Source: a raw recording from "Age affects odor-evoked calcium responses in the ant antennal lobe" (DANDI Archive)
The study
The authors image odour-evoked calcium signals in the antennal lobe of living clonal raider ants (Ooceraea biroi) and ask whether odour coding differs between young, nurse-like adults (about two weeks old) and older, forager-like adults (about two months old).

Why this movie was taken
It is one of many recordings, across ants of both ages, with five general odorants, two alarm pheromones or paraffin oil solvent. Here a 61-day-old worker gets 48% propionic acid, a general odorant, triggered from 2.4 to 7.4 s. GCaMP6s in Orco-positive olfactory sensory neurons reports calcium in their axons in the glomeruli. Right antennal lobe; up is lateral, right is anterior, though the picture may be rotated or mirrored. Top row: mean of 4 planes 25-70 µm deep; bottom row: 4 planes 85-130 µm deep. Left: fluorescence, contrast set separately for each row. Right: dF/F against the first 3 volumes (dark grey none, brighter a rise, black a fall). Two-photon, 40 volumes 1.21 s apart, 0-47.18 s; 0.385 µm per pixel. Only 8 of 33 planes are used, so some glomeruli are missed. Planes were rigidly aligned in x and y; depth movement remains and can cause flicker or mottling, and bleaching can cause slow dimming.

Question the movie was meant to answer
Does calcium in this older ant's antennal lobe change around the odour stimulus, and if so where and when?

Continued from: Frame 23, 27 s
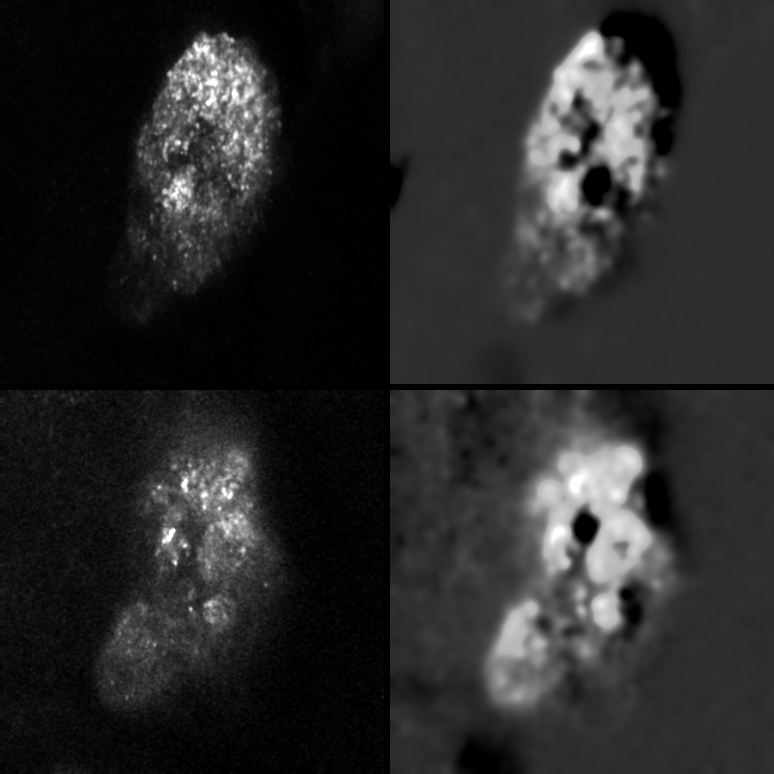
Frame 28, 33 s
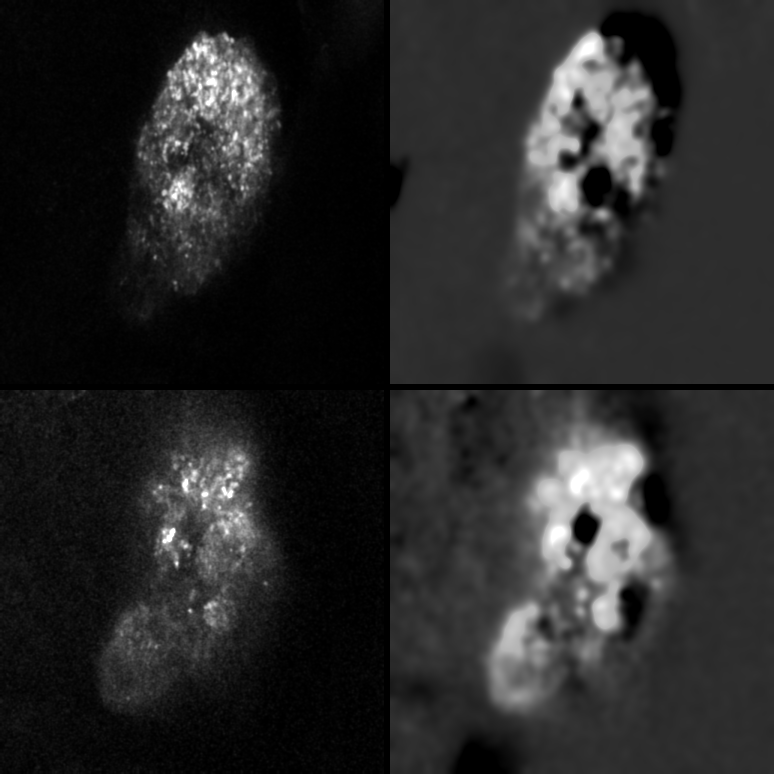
The antennal lobe probably makes a small depth slip and then settles back, about 20 to 25 s after the propionic acid valve closed. Within one volume, at 28 s, the lateral and far-anterior terminals of the deep lobe dim, the lateral ones by about a quarter. They recover gradually over the next four volumes and by 33 s are about as bright as before. The intense posterior terminals do not dim with them and look slightly more concentrated during the dip. Superficially, only faint patches beside the dim centre sharpen briefly.

A fast fall and slow recovery is the reverse of a typical odour-evoked calcium transient, which rises quickly and decays slowly. A pause in spontaneous firing could lower axonal calcium locally, but the texture changes too. During the dip the lateral terminals resemble their arrangement just after the 24 s return, and by 33 s they closely match the settled pattern of 27 s. That fits a lobe slipping partway back toward its post-swing depth and then settling again. No anterior swing accompanies the dip, so depth can shift with little sideways motion.

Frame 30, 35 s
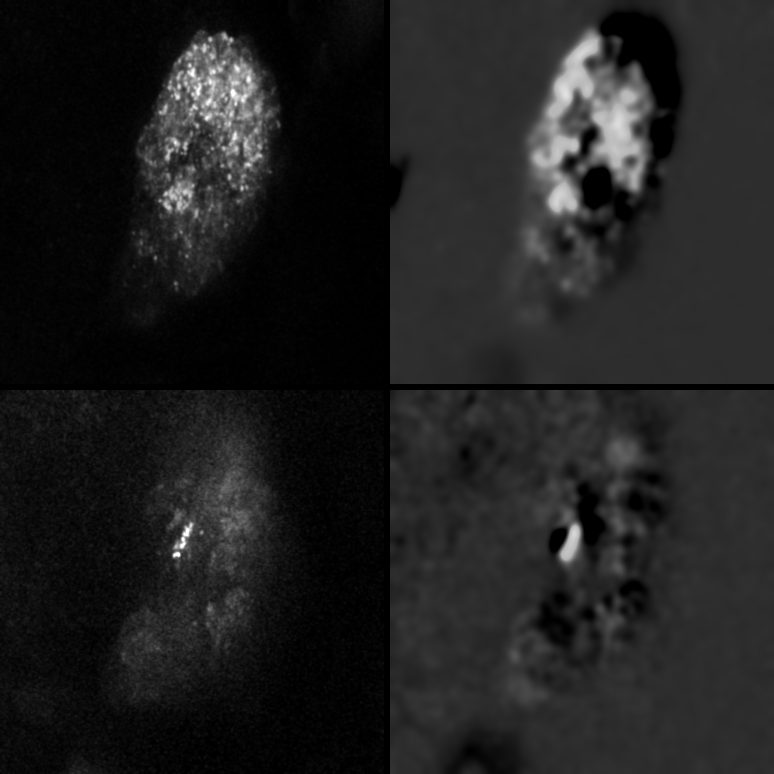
The antennal lobe probably begins a fourth body-driven movement, almost 28 s after the propionic acid valve closed. Its sensory terminals look unchanged at 34 s, then nearly all the deep ones fall close to baseline within one volume. The lateral terminals vanish, the rounded medial group of glomeruli blurs, and the small ring-like glomerulus separates into two smeared streaks, while the intense posterior group again becomes a slanting row of beads. Axonal calcium loss could dim separate glomeruli, but would not stretch one terminal group into a row.

The superficial cluster stays in place, and the superficial lobe dims only partly. If the planes are scanned from the surface downward, the brain may have started moving partway through this volume, after most superficial planes were recorded; that would explain why the deep lobe appears to collapse first.

Similar collapses came at 7 and 22 s, and the dim deep lobe at 0 s was probably another, since a swing followed it too. The intervals are then roughly 7, 15 and 13 s, so the contraction recurs irregularly and is unrelated to odour. An anterior swing next would support this.

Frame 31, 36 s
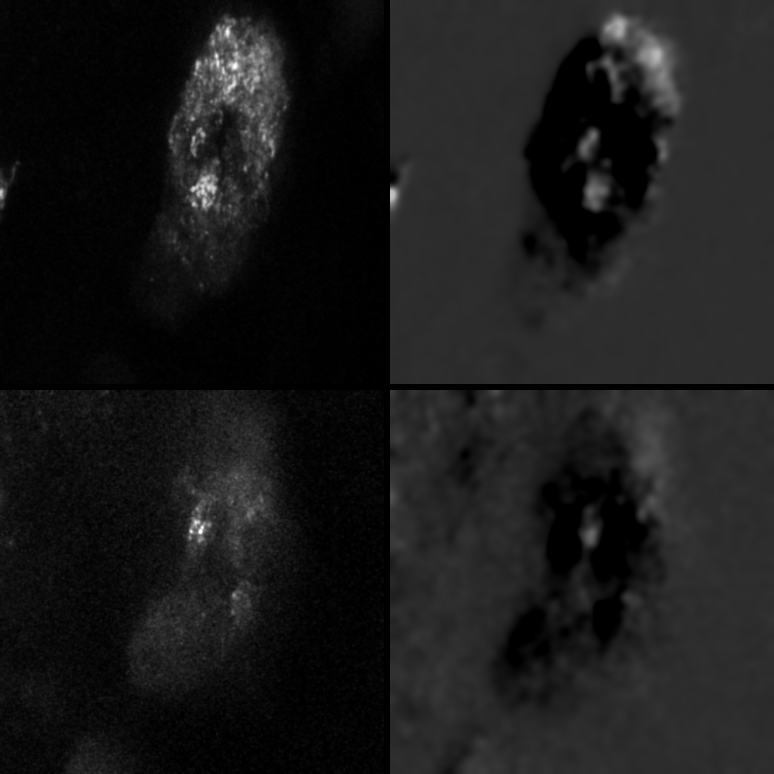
The antennal lobe makes the anterior, slightly lateral swing predicted at 35 s, nearly 29 s after the propionic acid valve closed, so a recurring body movement is now well supported. The superficial cluster and deep posterior terminals travel together, and the deep row of beads gathers into a compact group, as at 23 s. A bright structure also re-enters at the field's posterior edge, so it probably moves with the brain.

The cluster lands where its baseline dark patch had been and reads as a rise there, while most of the superficial lobe flips to an apparent fall. Because the baseline mixed several positions, neither sign requires a calcium change. The match with 23 s is incomplete: the small deep glomerulus remains a patch and the rounded medial group of glomeruli looks smooth, probably because this swing reaches a slightly different depth. The lobe has now swung at 1-2, 8, 23 and 36 s, once before the odour and twice well after it, perhaps through gut or head-muscle contraction.

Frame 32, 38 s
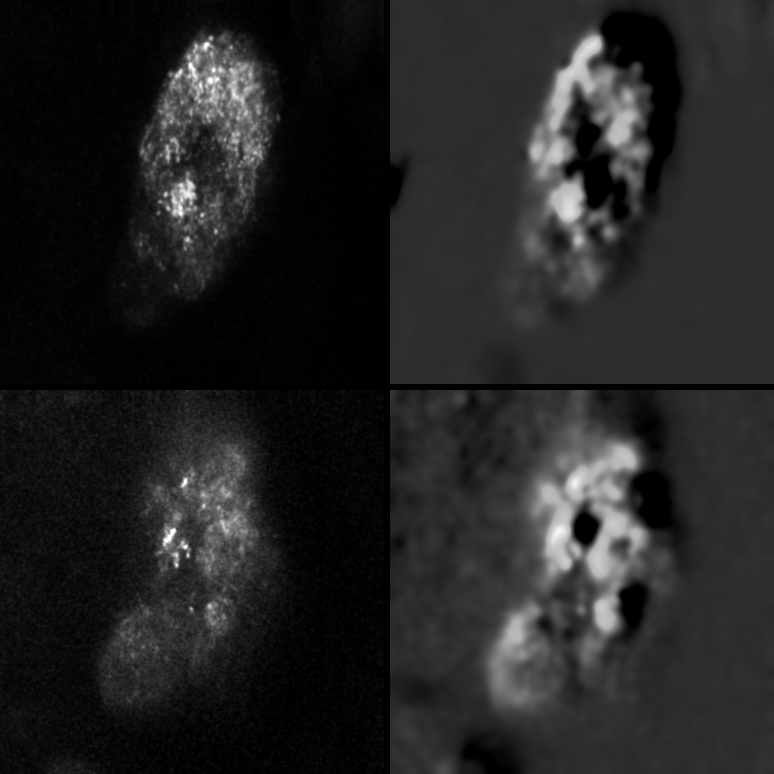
The antennal lobe springs back posteriorly and slightly medially about 30 s after the propionic acid valve closed, completing a fourth cycle of deep collapse, brief anterior swing and return. The superficial cluster, intense deep terminals and small deep glomerulus shift together by similar amounts, and the structure at the posterior field edge leaves again, so the surrounding tissue probably moves too.

Nearly all visible deep glomeruli brighten within this one volume, with dark patches where the displaced ones had been. Synchronous calcium entry could raise them together, but would not explain the anatomy returning as well: the compact posterior group splits into several spots, the rounded medial group of glomeruli regains texture, and the small glomerulus regains its form. The superficial and lateral terminals now match their arrangement at the 24 s return more closely than the settled pattern of 33 s, so each swing probably resets the slow depth drift. The brightening at 4 s now has further odour-free counterparts, here and at 24 s, leaving little to assign to propionic acid.

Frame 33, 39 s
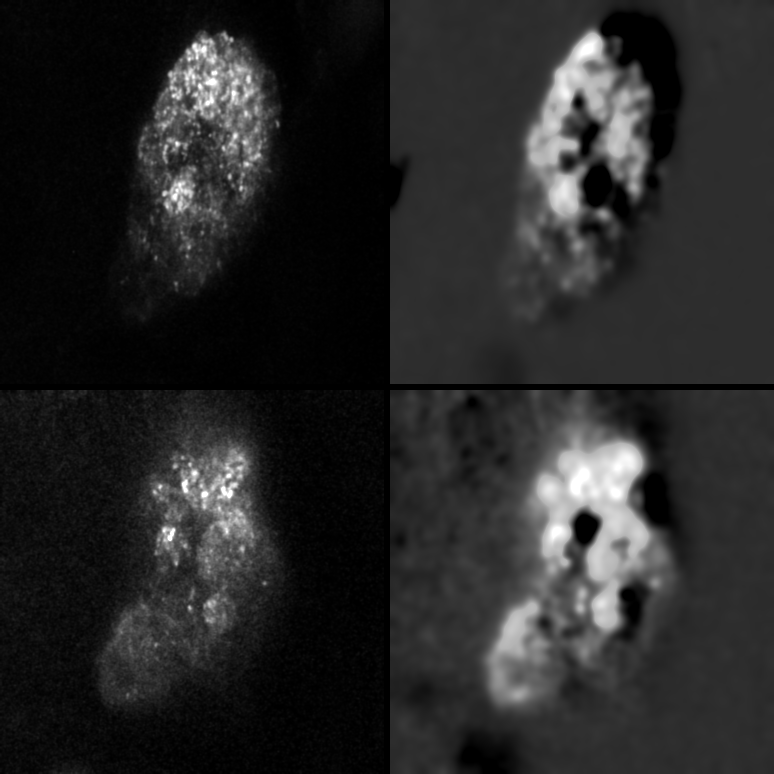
The antennal lobe is probably settling in depth after its fourth swing, about 31 s after the propionic acid valve closed, which brings denser sensory terminals into the imaged planes. With only slight sideways shift, the deep lobe's lateral terminals brighten by about half within one volume, from faint speckle with one or two bright spots into several groups of coarse, bright speckles. The rounded glomeruli anterior to the posterior terminals and the medial group also fill in, but the intense posterior terminals become fewer and more compact. Superficially, the lateral half brightens while the bright cluster becomes more diffuse.

The coarse lateral speckle resembles the superficial lobe's texture, so the deep planes may now cut shallower tissue. A similar brightening followed the earlier swings, at 10-12 s and 25-27 s. Spontaneous calcium activity in the lateral axons could add to it, but its timing after each swing favours movement over a late odour response.

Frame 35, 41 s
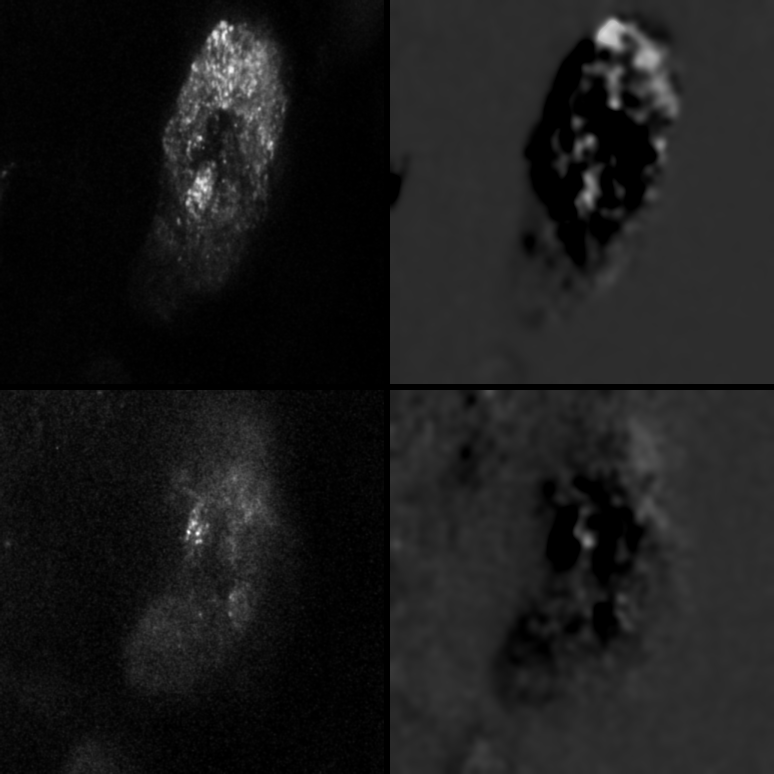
The antennal lobe makes a fifth anterior swing, nearly 34 s after the propionic acid valve closed, after its sensory terminals held an almost unchanged pattern through 40 s. The superficial cluster and the intense deep posterior terminals travel together, and most of the superficial lobe flips from an apparent rise to a fall although its terminals stay bright. In the deep lobe the lateral speckle collapses to haze, the rounded medial group of glomeruli turns smooth and the small glomerulus becomes a patch, so depth probably changed too; a calcium fall alone would not displace terminals or erase their anatomy.

This time the deep collapse and swing share one volume, probably because the movement began earlier in the scan. Streaking of the superficial terminals suggests the tissue was still moving. Only about 5 s separates this swing from the one at 36 s, the shortest gap so far, so the movement clearly recurs irregularly. Intermittent gut or head-muscle contraction remains plausible.

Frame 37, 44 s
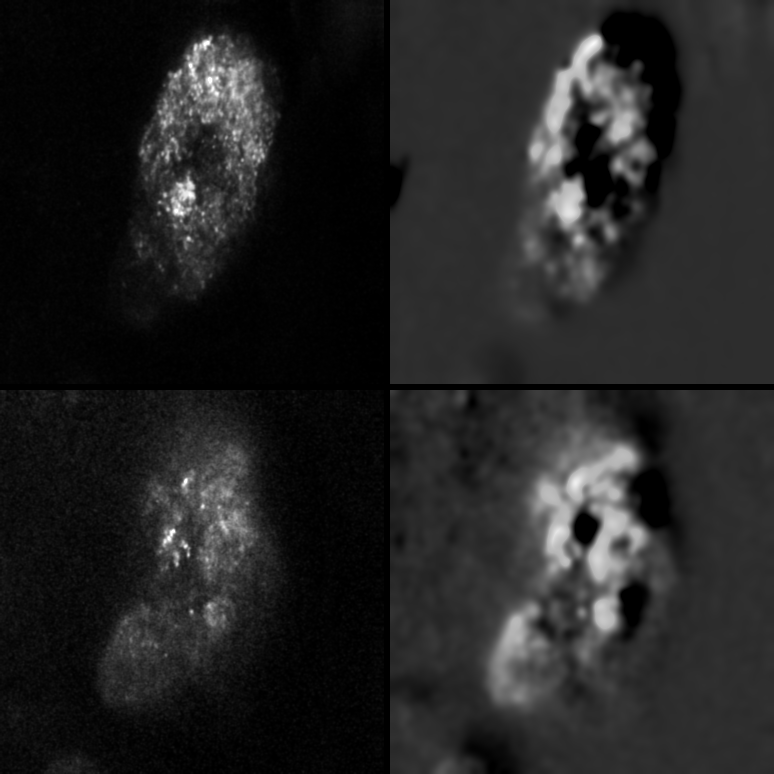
The antennal lobe stays forward for one more volume, then springs back posteriorly and slightly medially by 44 s, about 36 s after the propionic acid valve closed. At 42 s its superficial terminals lose their streaking, the cluster moves slightly further anteriorly and becomes compact, and the structure at the posterior field edge brightens, so the 41 s volume was probably caught mid-swing. Counting it, the lobe was out of place for two volumes, close to the two or three of earlier cycles; the movement varies in timing but not much in duration, which suits a stereotyped muscle contraction.

On return, almost every deep glomerulus brightens together and recovers its anatomy: the posterior terminals split into several spots, the small glomerulus rounds up and the rounded medial group of glomeruli regains its texture, brightest posteriorly. Dark patches remain where terminals had been. This is the third odour-free match to the 4 s brightening, after 24 and 38 s. Sensory axons may still change their calcium, but nothing here requires it.

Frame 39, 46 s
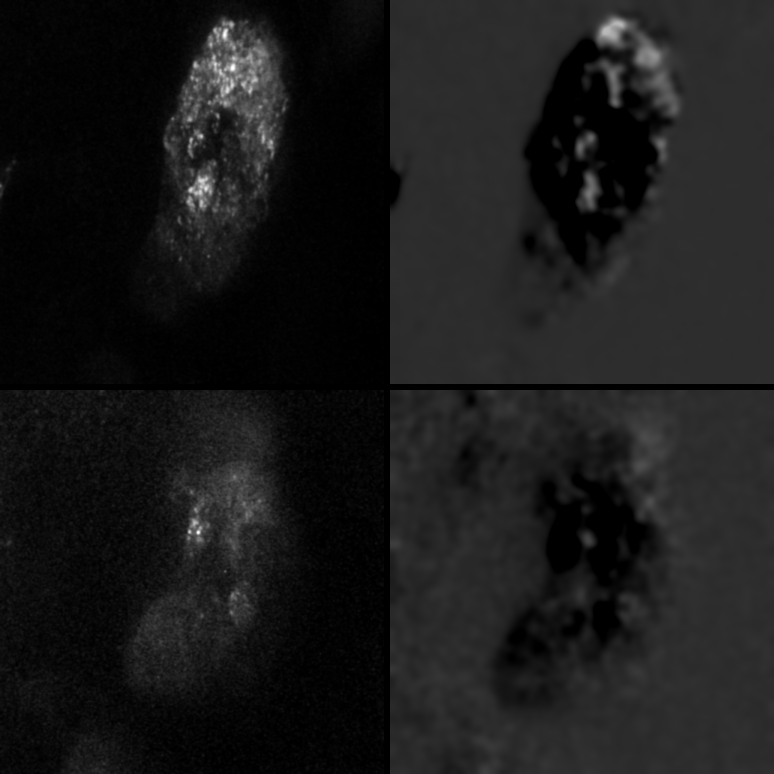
The antennal lobe settles and then swings anteriorly and slightly laterally for a sixth time, almost 39 s after the propionic acid valve closed. At 45 s the lateral deep terminals briefly gain coarse bright speckle while the lobe stays nearly still sideways, as after earlier swings. By 46 s that speckle is gone and the rounded medial group of glomeruli is a smooth haze. The superficial cluster, the deep posterior terminals and the small glomerulus have moved together, and tissue at the posterior edge and medial to the lobe shifts too. Most of the lobe now reads as a fall, with a rise along its anterior-lateral rim: displacement, not silenced axons.

The last swings came about 5 s apart, after earlier gaps of about 7, 15 and 13 s, so the contraction is irregular; it may have quickened, but one recording cannot establish a trend. By this late point, the sensory axons have shown no calcium change that can be confidently tied to propionic acid. A small response, especially around 4-6 s, could still be hidden by movement or lie in unseen glomeruli.

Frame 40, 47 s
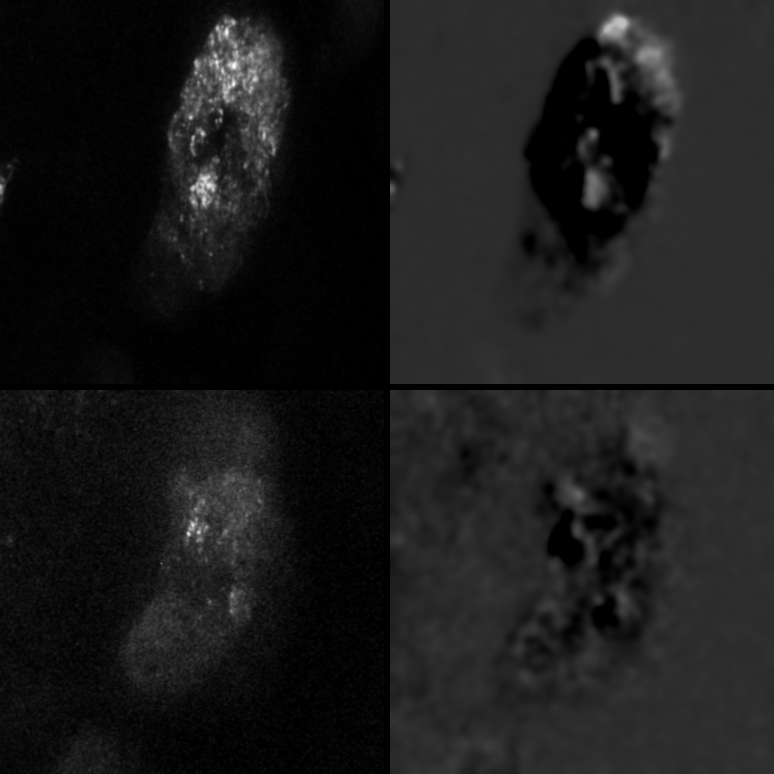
The antennal lobe stays in its forward position for a second volume, and its deep sensory terminals partly recover their brightness almost 40 s after the propionic acid valve closed. The superficial cluster becomes more compact and moves very slightly anteriorly, while tissue at the posterior field edge brightens, as it did at 42 s in the previous swing. The 46 s volume was therefore probably caught before the tissue had fully settled.

In the deep lobe, the broad apparent fall breaks into smaller patches and the rounded medial group of glomeruli returns close to baseline. The intense posterior terminals spread into a looser group extending laterally, and a small rise appears beside them. Calcium could contribute, but a slight depth change explains these differences together, and the deep lobe has slid back posteriorly by about a micrometre, so a return may be starting. The recording ends before it completes, so this cycle's duration is unknown. Overall, movement dominates the signal: no glomerular response to propionic acid can be assigned securely, but neither can a small one be excluded.

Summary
Orco-positive olfactory sensory neurons send axons from the antenna into the antennal lobe, where their terminals form glomeruli. Odour-driven spikes let calcium into those terminals, so GCaMP6s should brighten in the glomeruli an odour recruits.

In this forager-age ant, movement of the brain dominated that signal. The lobe was displaced anteriorly and laterally by about 9 µm at 1-2 s, before or just as the odour was triggered, and sprang back at 4 s, just after propionic acid onset, when many deep terminals brightened. They stayed bright at 5-6 s and collapsed at 7 s, before an anterior swing at 8 s and a return at 10 s. Similar swings came at 23, 36, 41-42 and 46-47 s, with returns at 24, 38 and 44 s; the last was still under way at the end. Each return restored both brightness and glomerular anatomy. The lobe also settled slowly between swings, probably in depth, along a similar path each time. An intermittent muscle contraction is the likely driver.

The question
This movie shows no calcium response to propionic acid that can be assigned to a glomerulus, and argues against a strong, lasting one in the glomeruli seen. Fluorescence changes around the odour, with deep terminals brightening at 4-6 s and dimming at 7 s, but nearly the same deep pattern returns at 10, 24, 38 and 44 s, and the same collapse recurs at 22 and 35 s. At 8 s, aligned with the same forward position before odour, the deep lobe is about a tenth dimmer, not brighter. At 5-6 s it is about a tenth brighter than the 12-18 s plateau, but so is the odour-free 21 s volume. The baseline volumes mix lobe positions, so even the 0 s frame shows strong false rises.

Other recordings support this. In the same ant, 3-hexanone raised the deep lobe gradually by about 55%, in several separate glomeruli, while the lobe was still; the rise outlasted the pulse by over 10 s. In another trial of propionic acid in this ant, with the lobe still, the deep average rose by at most about 7%, and was near baseline by the end of the pulse. A small response at 4-6 s, one in unimaged glomeruli, or one through Orco-independent receptors remains possible.

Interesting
1. The brain makes a stereotyped swing lasting two to three volumes, at irregular intervals of about 7, 15, 13, 5 and 5 s. The same ant swung irregularly late in its 3-hexanone recording, but not in its other propionic acid trial, so the movement is neither constant nor odour-locked. Gut pumping or head-muscle contraction could drive it. I am confident of the movement but not its cause. Filming the mouthparts and antennae, or recording muscle activity, during fast imaging would test this.

2. A few deep posterior terminals, and the superficial cluster, stay much brighter than their neighbours throughout. They could have dense axons, high GCaMP expression or high resting calcium. The contrast is certain, its cause unknown. A calcium-insensitive red marker in the same neurons, or antennal nerve section, would separate these.

3. Fine branched processes posterior to the deep lobe are faint at 0 s and 4-6 s, strengthen from 8 s, move with the lobe, are brightest near 11 s and fade to a faint thread by 16-18 s. They may be neurites or autofluorescent tracheae coming into focus with a depth shift; identity is uncertain. GCaMP-negative ants and anti-GFP staining would distinguish them.

